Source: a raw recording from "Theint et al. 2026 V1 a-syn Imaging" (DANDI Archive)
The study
Lewy body dementias involve alpha-synuclein aggregates in cortical neurons and impaired visual perception. The authors inject primary visual cortex (V1) of Thy1-jRGECO1a mice with alpha-synuclein pre-formed fibrils, which seed aggregates, or a control solution, and image the awake mice through a cranial window over the following months.

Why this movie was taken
It is one of many sessions, with gratings or a black screen, collected to compare neuronal activity between groups and over time. This is the 2-month grating session; the injection given is not stated. Two-photon imaging, upper layers of V1, head-fixed. jRGECO1a brightens when neurons and their processes fire; it does not report aggregates. Left: fluorescence. Right: same field, dF/F against each pixel's 30th percentile, 0 to +108%; faint flickering grain is photon noise. By protocol, gratings in one of 8 directions were shown to the opposite eye for 1 s, then 3 s gray; onsets and directions are not in the file. Excerpt of a longer recording: 59.6 s, 0.4 s per frame (4 raw frames averaged), 1.1 µm pixels. Aligned in-plane only; depth motion and bleaching uncorrected; smoothed, cropped, possibly rotated or mirrored.

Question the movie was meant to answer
Which neurons are active during grating viewing, when, and how strongly?

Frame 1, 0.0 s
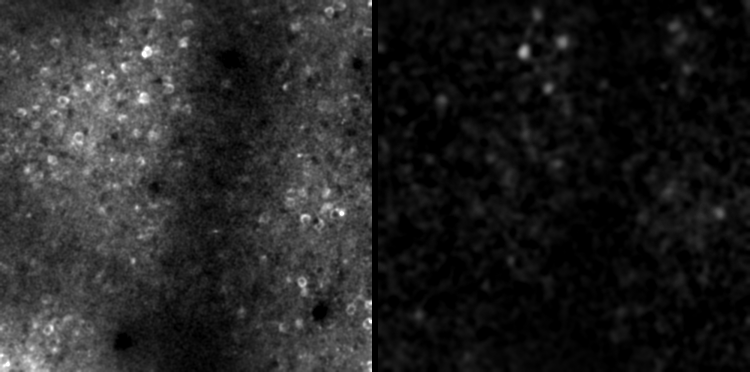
The tissue is upper-layer V1 of an awake mouse, where excitatory neurons fire sparsely amid a dense mesh of dendrites and axons, the neuropil. Thy1 drives jRGECO1a mainly in pyramidal cells, and many somata appear as rings because the indicator fills the cytoplasm and is largely kept out of the nucleus. The round dark holes are probably vessels cut across, and the broad dim band is probably the shadow of a larger vessel nearer the surface, so weak signals there may be missed.

When a neuron spikes, calcium enters through voltage-gated channels and the indicator brightens, then fades over a few hundred milliseconds or more as calcium is cleared. In mouse V1, many neurons prefer particular grating directions, so each stimulus should recruit a different subset. The study asks whether seeded alpha-synuclein aggregates alter this activity; this animal's injection is unknown, and aggregates are not visible here.

At this moment the network is mostly quiet. A handful of somata are above baseline, most strongly a cell in the densely labelled patch beside the dim band and a few of its neighbours, while the neuropil stays low. Whether they are answering a grating, finishing an earlier response or firing spontaneously cannot be told from one frame.

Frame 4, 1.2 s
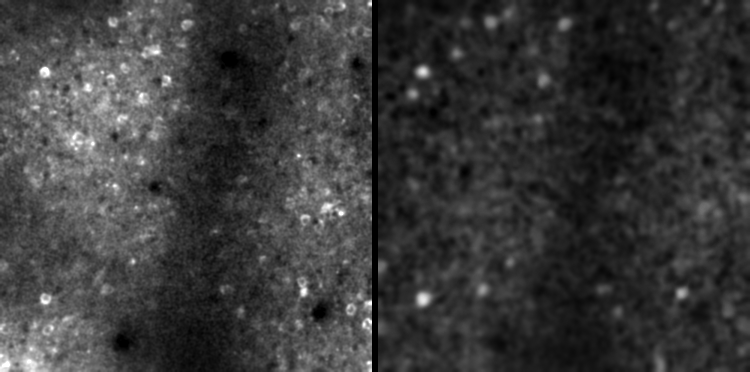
The few cells that were active at the start decay within about 0.4 s, as expected when spiking stops and calcium is cleared, and the network is almost silent at 0.8 s. By 1.2 s a different, scattered set of somata is bright, and the neuropil rises across the field, least under the shadow band.

A shared volley of input, such as a grating onset, could do this: tuned cells would fire while axons and dendrites of many neurons raise the neuropil. A burst of arousal or running could too.

However, several ring-shaped somata visible at 0.8 s fade or lose their outline just as new rings appear elsewhere, and a few spots drop below baseline. That exchange suggests that the brain moved in depth, bringing other cells into the plane, perhaps because the mouse moved. Some of these "responses" are therefore probably not spiking; whether they decay in place or the former cells return should help separate the two.

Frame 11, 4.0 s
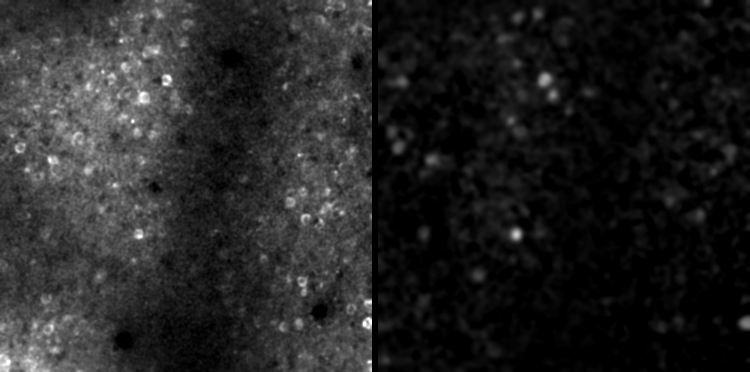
Activity passes among small, changing groups of neurons while shared input comes and goes. The field-wide neuropil rise fades by 2.0 s, but the neuropil climbs again at 2.4 s and is raised about 11% across the field at 3.2-3.6 s, so more than one bout of shared input reaches these cells. In the densely labelled side away from the band, one soma brightens at 1.6 s, a neighbour joins at 2.0 s, and four adjacent cells are bright at 2.4 s, along with a strong cell near the band. All have dropped by 3.2 s, when a different soma near the band leads, with a short process that is probably a proximal dendrite. The first cell of the cluster then brightens modestly again at 3.6 s, probably a second bout of spiking.

This staggered recruitment could reflect shared input or local excitation, but stimulus times are unknown; mouse V1 generally intermixes direction preferences, so adjacency alone need not mean shared tuning.

The earlier question is partly answered: the bright lower cell from 1.2 s fades in place while its ring persists, which favours spiking for that cell. Depth motion may still explain some weaker changes. By 4.0 s the neuropil is low, with only a few somata active.

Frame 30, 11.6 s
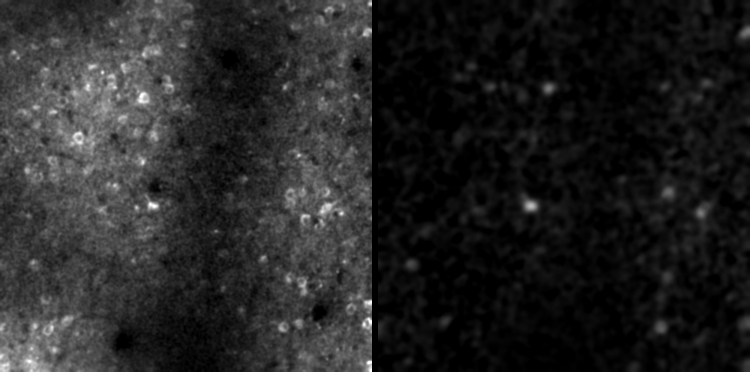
The network now alternates between near silence and shared volleys, each with a largely different set of firing neurons. At 5.2 s few somata are active. By 6.4 s the neuropil rises across the field and three somata on the densely labelled side fire strongly. The volley lasts until 7.6 s, peaking near 7.2 s, while a soma across the band climbs step by step to the brightest in the field. At 8.0 s the neuropil is silent, but one of the first three cells brightens again as the rest fall, so it probably fired a few more spikes. At 10.0-10.4 s the neuropil rises again, but the strongest somata are others, including two near the shadow band that were also bright at 4.0 s, and a lower cell that had fired strongly at 4.4-4.8 s.

The two volleys fit gratings of different directions driving differently tuned cells. Together with the rise at 2.4-3.6 s they recur roughly every 4 s, matching the protocol. The 1.2 s rise does not fit that rhythm, so arousal or spontaneous input remains possible. By 11.6 s the volley is over; a different soma beside the small vessel is brightest, though some outlines have changed, so depth motion may contribute.

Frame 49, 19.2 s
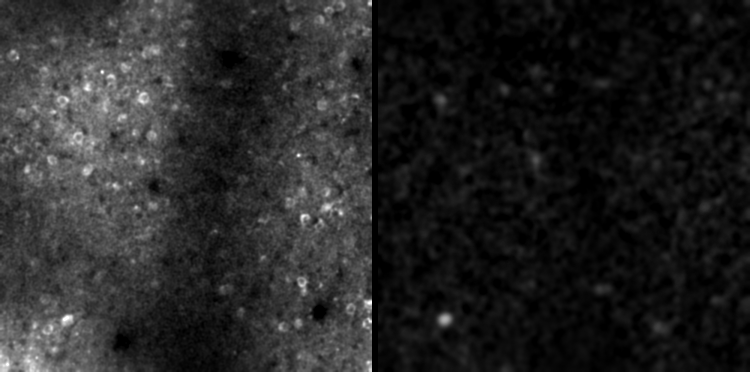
The network produces two more rhythmic volleys, near 14.0-14.4 and 18.0-18.4 s, continuing the roughly 4 s rhythm from the two before and strengthening the case for grating responses. Without onset times, this remains an inference.

The first has a forerunner: the neuropil jumps abruptly at 12.4 s with a few somata active, and is ebbing by 13.2 s. It then builds again from 13.6 s to a larger peak at 14.4 s as different cells fire strongly, including one in the densely labelled lower corner and one beside the shadow band that stays at its maximum from 14.4 to 14.8 s. The early surge comes off the rhythm, so arousal or spontaneous input may have preceded the visual response, though changing ring outlines mean depth motion may contribute. By 15.2 s the neuropil is low, while the cell beside the band is still fading.

After a quiet 16.8 s, the next volley is weaker in the neuropil, about 8%, and mostly recruits other somata; one across the band lights up with a short process, probably a proximal dendrite. The lower-corner cell responds again, more weakly, perhaps because of broad tuning. At 19.2 s a different lower soma, rising since 18.4 s, is bright amid quiet neuropil, so it may be firing spontaneously or late.

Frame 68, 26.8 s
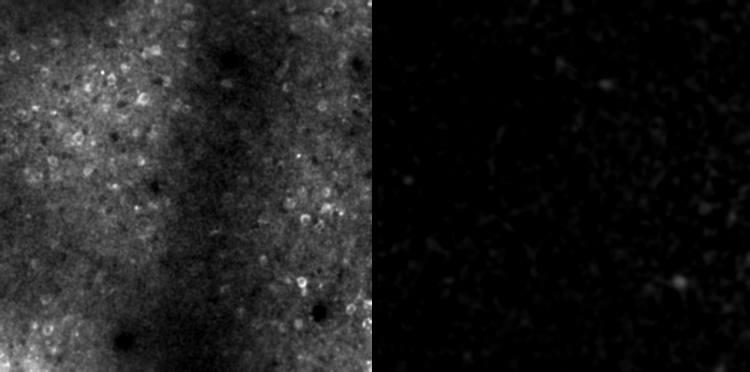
The network fires two more volleys on the roughly 4 s rhythm, near 21.6 and 25.6 s, further supporting grating responses. Before them, at 19.6 s, the neuropil rises off the rhythm, about 10%, as the lower-corner soma that was rising at 19.2 s reaches its maximum; arousal or spontaneous input could explain this surge. Outside these surges activity is sparse: at 20.4 s a single soma in the densely labelled patch fires amid silent neuropil, and at 24.4 s another, near the band, leads a few weaker cells. These look more like spontaneous or loosely timed spiking.

At 21.6 s the neuropil rises as one soma in the dense patch becomes very bright, with two across the band and a string of weaker cells along its edge. The brightest cell is back to baseline by 23.2 s, and its ring is visible before and after, so a burst of spikes explains it better than depth motion.

At 25.6 s the neuropil rises comparably, but only two somata stand out. Neuropil pools axons and dendrites from many cells, including some outside this plane, so this stimulus probably suited few of the neurons imaged here. By 26.8 s the network is nearly silent.

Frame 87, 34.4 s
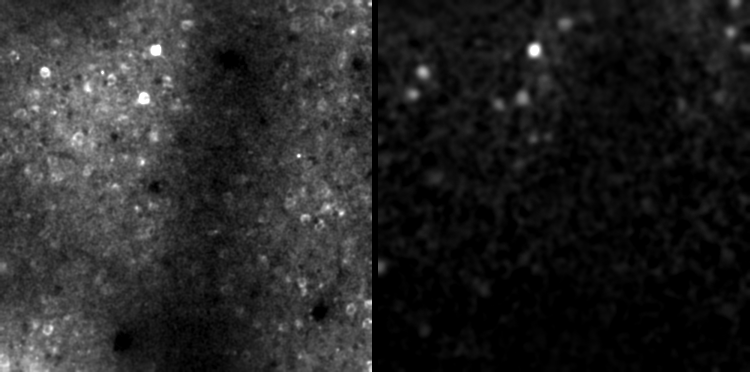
The network fires a strong and then a weak shared volley, 28.4-30.4 s and 33.2-34.4 s, so the roughly 4 s rhythm persists. The first begins abruptly at 28.4 s, with its highest neuropil and a soma in the far upper corner across the band that is back to baseline by 29.2 s. The neuropil ebbs and lifts slightly again at 30.0 s. The second is low in the neuropil, at most about 6% at 34.0 s, with a lapse at 33.6 s.

Within both volleys the firing somata change. One soma beside the shadow band is near baseline at 29.2 and 33.2 s, but becomes the brightest cell at 30.0-30.4 and 34.4 s. It also fired at 2.4, 10.4 and 14.4 s, so its bursts recur close to one point in the 4 s cycle, as expected of a stimulus-locked cell. Answering several gratings could mean broad direction tuning. Stimulus times would be needed to tell.

A soma in the dense patch, weak at 28.0 s, fires strongly at 33.2 s and drops by 34.4 s, so a brief burst is likely. Several weaker cells also appear at both 28.0 and 33.2 s, with their rings clearer then, so part of that repetition may be the plane returning to a similar depth rather than a recurring ensemble.

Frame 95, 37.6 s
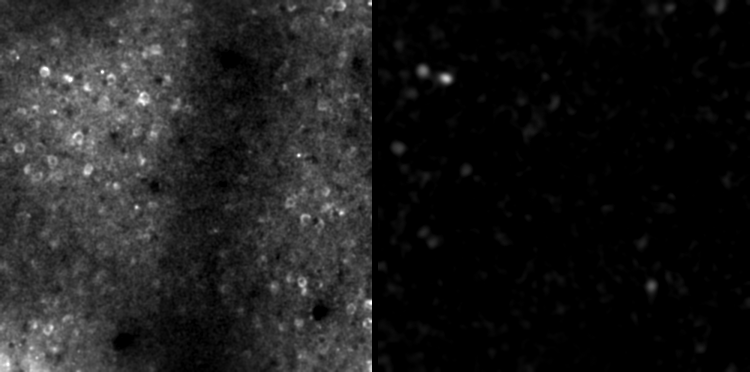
The network falls silent, then fires another shared volley about 4 s after the one at 33.2 s, again consistent with a grating response. The cell beside the shadow band is fading at 34.8 s and back to baseline by 35.6 s. It fires once more at 36.8 s, about half as strongly, and is quiet again by 37.6 s, so it takes only a small, early part in this volley.

Firing resumes before the main shared rise: at 36.4 s scattered somata are active amid low neuropil, perhaps spontaneously or as the earliest responders. The neuropil climbs at 36.8 s and is raised across the field by 37.2 s, when the strongest cells are others, notably a close pair in the dense patch. One of the pair also fired at 34.4 s while its partner was quiet, so they probably differ in tuning. By 37.6 s the neuropil has collapsed while the pair is still fading, its partner now the brighter.

The brightest soma at 36.4 s, near the lower vessel, has no clear outline before or after, so depth motion may explain it as well as a burst. The bright cell near the band keeps its ring, favouring spiking.

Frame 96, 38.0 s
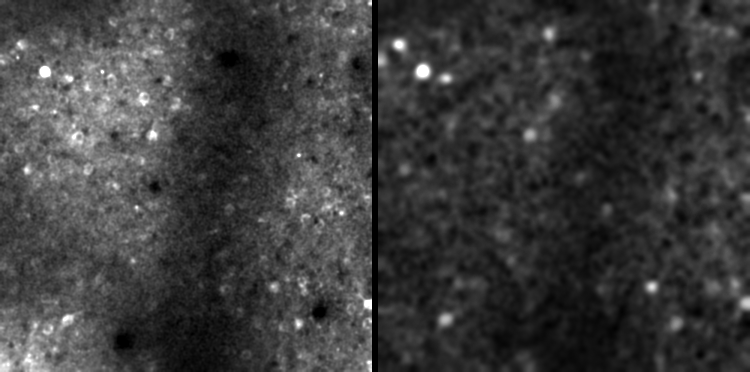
The volley that seemed over at 37.6 s resumes: the neuropil is raised again across the field to about 17%, least under the shadow band, and one neuron of the close pair fires very strongly. Its ring becomes a saturated disc in the same place, so a burst of spikes is much likelier than depth motion. Its partner stays bright, a little above its level at 37.6 s, so the two follow different time courses. A soma beyond the pair and a few scattered cells also brighten.

The neuropil's fall at 37.6 s need not mean motion. In Thy1-jRGECO1a mice the indicator loses half its response in 0.11-0.18 s after visual responses [PMC6181368], so a pause in input can clear most of the signal within 0.4 s, and the outlines changed little as it fell. It is the return that is less certain: several rings fade and others appear at 38.0 s, so a depth shift may add to this rise. Coming only 0.8 s after the 37.2 s rise, this is more likely a continuing or late part of the same presumed grating response than a new stimulus, though arousal could contribute.

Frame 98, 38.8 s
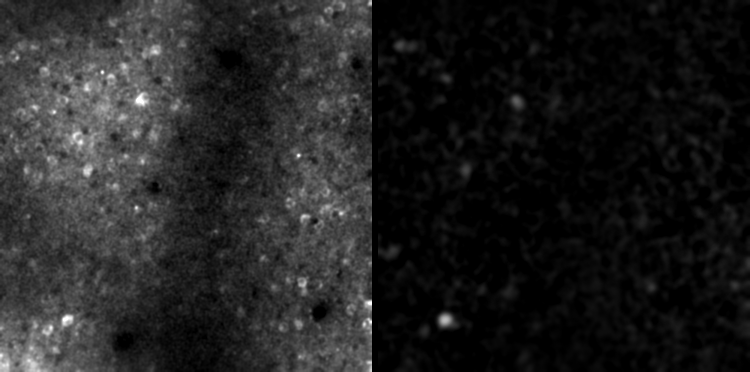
The shared volley ends at 38.4-38.8 s, and one neuron outlasts the rest. In the densely labelled lower corner, a soma already active at 38.0 s becomes very bright at 38.4 s while the neuropil is falling, with faint strands beside it that may be its dendrites. It stays in place and is still the brightest cell at 38.8 s, so a late burst followed by calcium clearance fits well. Its late peak suggests that cells differ in timing within one presumed grating response.

The saturated soma in the dense patch drops to about a third of the display limit within 0.4 s and to near baseline by 38.8 s. The short half-decay of this indicator in Thy1 mice allows that once spiking stops, so a simple burst still explains it best.

By 38.8 s the neuropil and most somata are near or below baseline. Many outlines have also changed, with some rings lost and others sharper, so this silence probably combines falling activity with a depth shift.

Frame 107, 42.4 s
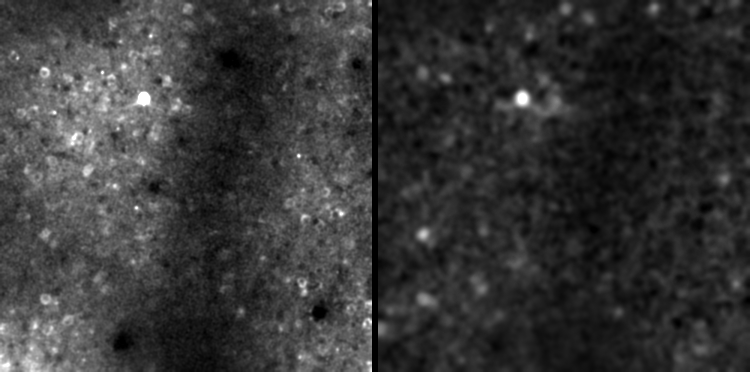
The network stays nearly silent through 39.2-40.8 s, then fires another shared volley at 41.2 s, about 4 s after the 37.2 s rise, which again fits a grating response. The neuropil first rises most in the densely labelled patch, dips at 42.0 s when the lower field is silent, and is raised across the whole field at 42.4 s, though still least under the shadow band.

Different neurons peak in turn within this volley. A soma at the lower edge of the patch is brightest at 41.2 s, dims in place at 41.6 s and is near baseline by 42.4 s. A second, weak at 41.2 s, peaks at 41.6 s, and a third near the band becomes brightest only at 42.4 s, with faint flanking strands that may be its dendrites. The first and third somata were visible in place beforehand, favouring spike bursts. The order could reflect different response latencies, stimulus offset or local recurrent input.

The fine outlines of the tissue change sharply as the volley begins, so a movement in depth probably accompanies it. Some of the uneven early rise may come from that movement rather than from neuropil firing.

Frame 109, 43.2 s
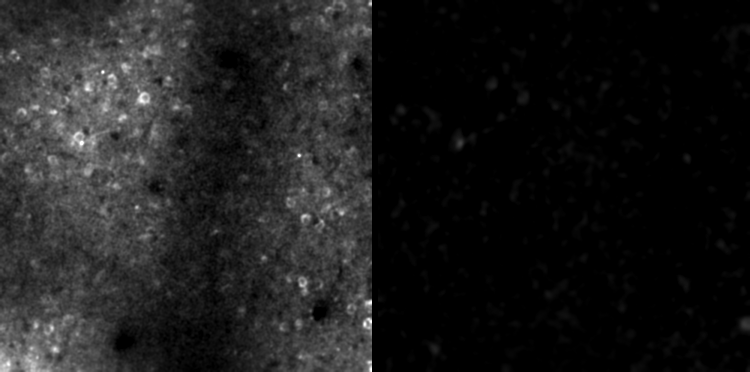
The shared volley ends and the network returns to near silence, as expected if the presumed grating has gone off and calcium is being cleared. The neuropil drops across the field by 42.8 s and is at or below baseline by 43.2 s. The volley therefore lasted roughly 1-1.5 s, which fits a 1 s stimulus plus indicator decay.

The neuron near the band, brightest at 42.4 s, dims by 42.8 s and is only weakly above baseline at 43.2 s, when its filled disc has become a ring in the same place. This stepwise decay supports a spike burst followed by calcium clearance.

Two somata on the lower side of the field disappear faster, and their outlines are lost by 43.2 s while rings across the band sharpen, so a depth shift probably exaggerates the silence. One soma in the dense patch stays faintly raised beside a thin process, probably a dendrite; weak firing or that shift could explain it.

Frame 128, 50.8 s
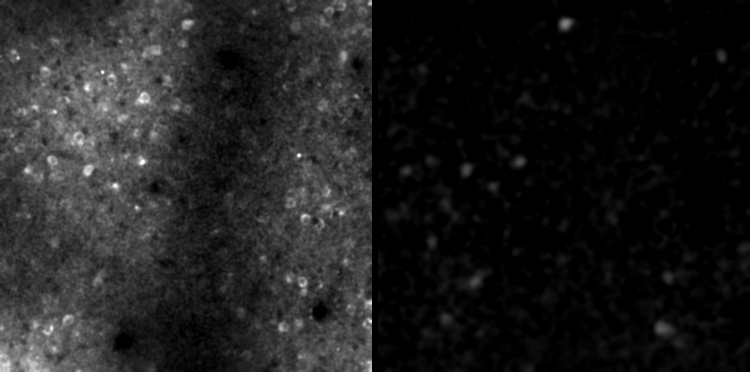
The network fires one clear shared volley, then a second carried mainly by a few strongly firing cells. After silence at 44.4 s, the neuropil rises in two steps at 44.8 and 45.6 s, roughly 4 s after the 41.2 s volley, again fitting a grating response. Many somata brighten only moderately, and the lower part of the field stays low, so input may have been uneven, though tissue tilt or depth motion could contribute.

The neuropil is back to baseline by 46.4 s. At 47.2 s it lifts briefly off the rhythm as one soma beside the small vessel stands out, perhaps from arousal or spontaneous input. The next rhythmic volley comes at 50.0-50.4 s: the neuropil reaches only about 6%, but a soma at the lower edge of the dense patch fires to the display limit with a few others. A grating suiting few neurons here could explain this.

One dense-patch cell, near the shadow band, starts earlier: it is bright at 48.4 s, peaks at 48.8 s, rises again at 50.4 s and is weaker in place at 50.8 s, suggesting repeated spiking. By then the neuropil is quiet and the brightest cell is a soma at the band's edge, about 16 µm from the one that led at 45.6 s, perhaps firing late or spontaneously.

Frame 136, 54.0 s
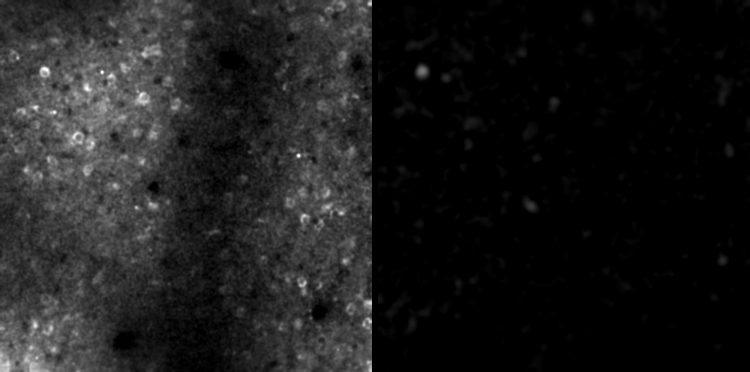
The network fires two shared surges, only the second on the roughly 4 s rhythm. After near silence at 51.2 s, the neuropil rises across the field at 52.0 s with mostly moderate soma activity. That is off the rhythm and less than 2 s after the previous volley, so arousal or spontaneous input may explain it better than a grating. The neuropil dips at 52.4 s and partly recovers at 52.8 s. This indicator clears quickly enough in Thy1 mice for a pause in input to produce such a dip, so motion need not be involved.

One soma near the small vessel brightens in place from 52.4 to 52.8 s, despite the fluctuating neuropil, and is quiet by 53.6 s, favouring a brief burst.

The neuropil is only slightly raised at 53.6 s, mainly across the band, as three somata fire: two neighbours in the dense patch, one of them strong, and a strong one across the band, fitting a grating that suits few cells here. By 54.0 s the brightest dense-patch cell has faded to a bright ring in place, supporting spiking. The cell across the band has dropped to a weak trace, about as far as clearance alone would take it. The neuropil is silent at this moment.

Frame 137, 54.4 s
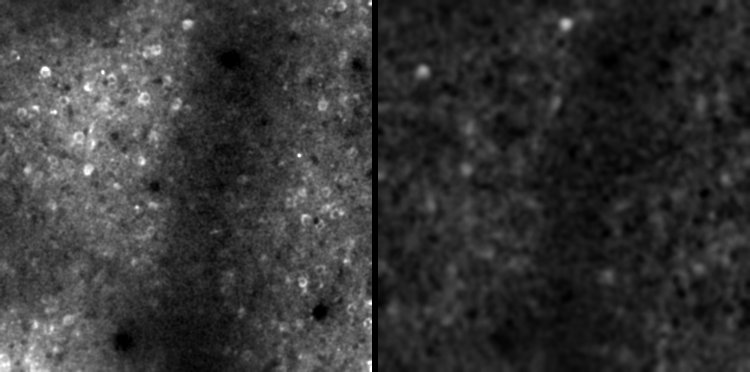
The presumed grating response now reaches the whole network: the neuropil, only slightly raised at 53.6 s and silent at 54.0 s, jumps to about 14% across the field, least under the shadow band. The few somata that fired at 53.6 s were therefore probably early responders, and the main shared input arrives with this rise. Many ring outlines change at the same step, with rings across the band dimming while others sharpen, so a depth shift may add to the brightness.

The dense-patch neuron that led the volley stays bright in place and is somewhat brighter than at 54.0 s, consistent with a few added spikes on top of falling calcium. Lower in the patch, a soma seen as a ring at 54.0 s now fills in and brightens modestly, so it probably fired. The strongest newcomer, at the band's edge, lies where a soma was bright at 50.8 s, so it is probably the same neuron firing again rather than a cell newly brought into the plane.

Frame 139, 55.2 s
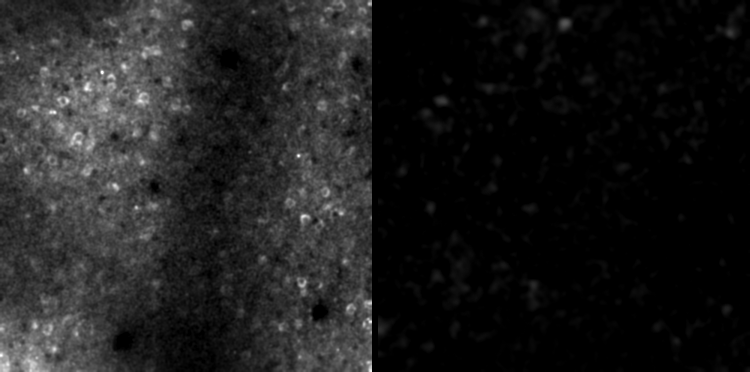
The presumed grating response ends, and the network falls back to near silence as shared input stops and calcium is cleared. The neuropil drops sharply by 54.8 s and is at or below baseline across most of the field by 55.2 s.

The neuron at the band's edge outlasts the rest: it dims in steps but stays the brightest cell at 55.2 s, and its ring remains in place. That favours real spiking, with some firing continuing after the shared input stopped.

The dense-patch neuron that led the volley loses nearly all its signal by 54.8 s, leaving a faint ring. The indicator's half-decay of 0.11-0.18 s in Thy1 mice [PMC6181368] allows such a fall once spiking stops, although outlines change at this step and a depth shift may have added to it. At that moment a close pair and a lower soma stand out in the same patch, then fade by 55.2 s. The lower soma was already weakly raised, which fits a brief late burst, but with outlines changing around them, depth motion could explain the pair equally well.

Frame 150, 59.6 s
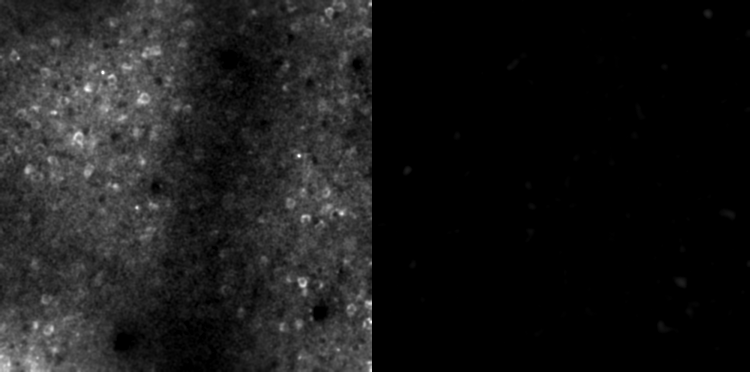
The network stays quiet through 56.4 s, then fires another shared volley that fits the roughly 4 s rhythm and again suggests a grating response. The neuropil rises across the field at 56.8 s and stays high to 57.6 s, while the leading neurons change. A lower-corner soma and one near the lower vessel are strong at 56.8 s; by 57.6 s the first has dimmed in place and the second is near baseline. A neuron at the far upper corner across the band strengthens, and another beyond the band newly appears. The band-side neuron that fired at 30.0-30.4 and 34.4 s fires throughout and peaks at 57.2 s, again at much the same point in the cycle.

By 58.0 s the neuropil is back to baseline, yet a soma at the lower edge of the dense patch brightens, peaks strongly at 58.4 s and is nearly gone at 58.8 s, a late burst after the shared input. The upper-corner cell fades more gradually, over about 1.2 s, suggesting that its spiking tails off. By 59.6 s nearly all cells and neuropil are at or below baseline. This fits the gray interval, though depth motion or bleaching may deepen the silence.

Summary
In upper V1, pyramidal neurons fire sparsely within a dense neuropil of axons and dendrites. When many receive input together, jRGECO1a rises across the neuropil while a small subset of somata fires strongly; calcium clearance then returns both toward baseline, often within 0.4-0.8 s.

The network alternated between near silence and shared volleys about 4 s apart: 2.4-3.6, 6.4-7.6, 10.4, 14.4, 18.4, 21.6, 25.6, 28.4-30.4, 33.2-34.4, 37.2-38.4, 41.2-42.4, 44.8-45.6, 50.0-50.4, 53.6-54.4 and 56.8-57.6 s. Those near 18.4, 34 and 50 s were weak in the neuropil. Soma bursts shared the rhythm (period about 3.9 s), being three to five times as frequent at its peak as in its quiet part. The spacing matches the grating protocol, so these are probably visual responses. This mouse's black-screen session a month earlier had field-wide rises but no such rhythm; its 1-month grating session showed it only weakly in somata and not in neuropil.

The firing subset changed between volleys, as direction tuning would predict, and also within them. Sparse firing continued between volleys. Depth shifts probably inflated some abrupt rises, as at 38.0, 41.2 and 54.4 s, and bleaching may deepen the final silence.

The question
The movie answers this partly. Which and when: small, changing groups of somata on both sides of the shadow band were active, with shared volleys roughly every 4 s. The frames from 5.2 to 11.6 s show this alternation best, and 41.2-43.2 s shows neurons peaking in turn and decaying in place.

How strongly: the neuropil typically rose 6-17%, many somata moderately, and about a dozen reached or approached the display limit of +108% at least once, so their true peaks are unknown. Their quick falls do not argue against spiking: in Thy1-jRGECO1a mice the half-decay is only 0.11-0.18 s [PMC6181368].

Without onsets and directions, stimulus locking and tuning cannot be established. One session of unknown injection says nothing about alpha-synuclein's effect.

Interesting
1. One band-side neuron fired close to the same point in the 4 s cycle, at 2.4, 10.4, 14.4, 22.4, 30.0-30.4, 34.4 and 57.2 s, skipping other cycles; a weaker burst at 36.8 s was the main exception. Repeated or neighbouring directions, or broad tuning, could explain this. Confidence is moderate for the timing, low for tuning. Others fired late, such as the lower-corner soma at 38.4 s and a patch-edge soma at 58.4 s, but without a fixed phase. Test: align activity to logged onsets and directions.

2. Neuropil and somata were partly uncoupled. At 25.6 s the neuropil rose clearly but only two somata stood out; at 48.8-49.6 s a few somata fired strongly with little neuropil rise. In mouse V1 neuropil answers gratings more reliably than single somata [PMC5519560], and it may report input or cells outside the plane. Confidence is moderate that they differ, low on cause. Test: volumetric imaging, with separate axonal and soma-targeted indicators.

3. Off-rhythm surges at 1.2, 12.4, 19.6, 47.2 and 52.0 s could be arousal, running or spontaneous input. Confidence is low, since outline changes accompany some of them. Test: record pupil and running, with a calcium-insensitive second fluorophore to measure depth shifts.

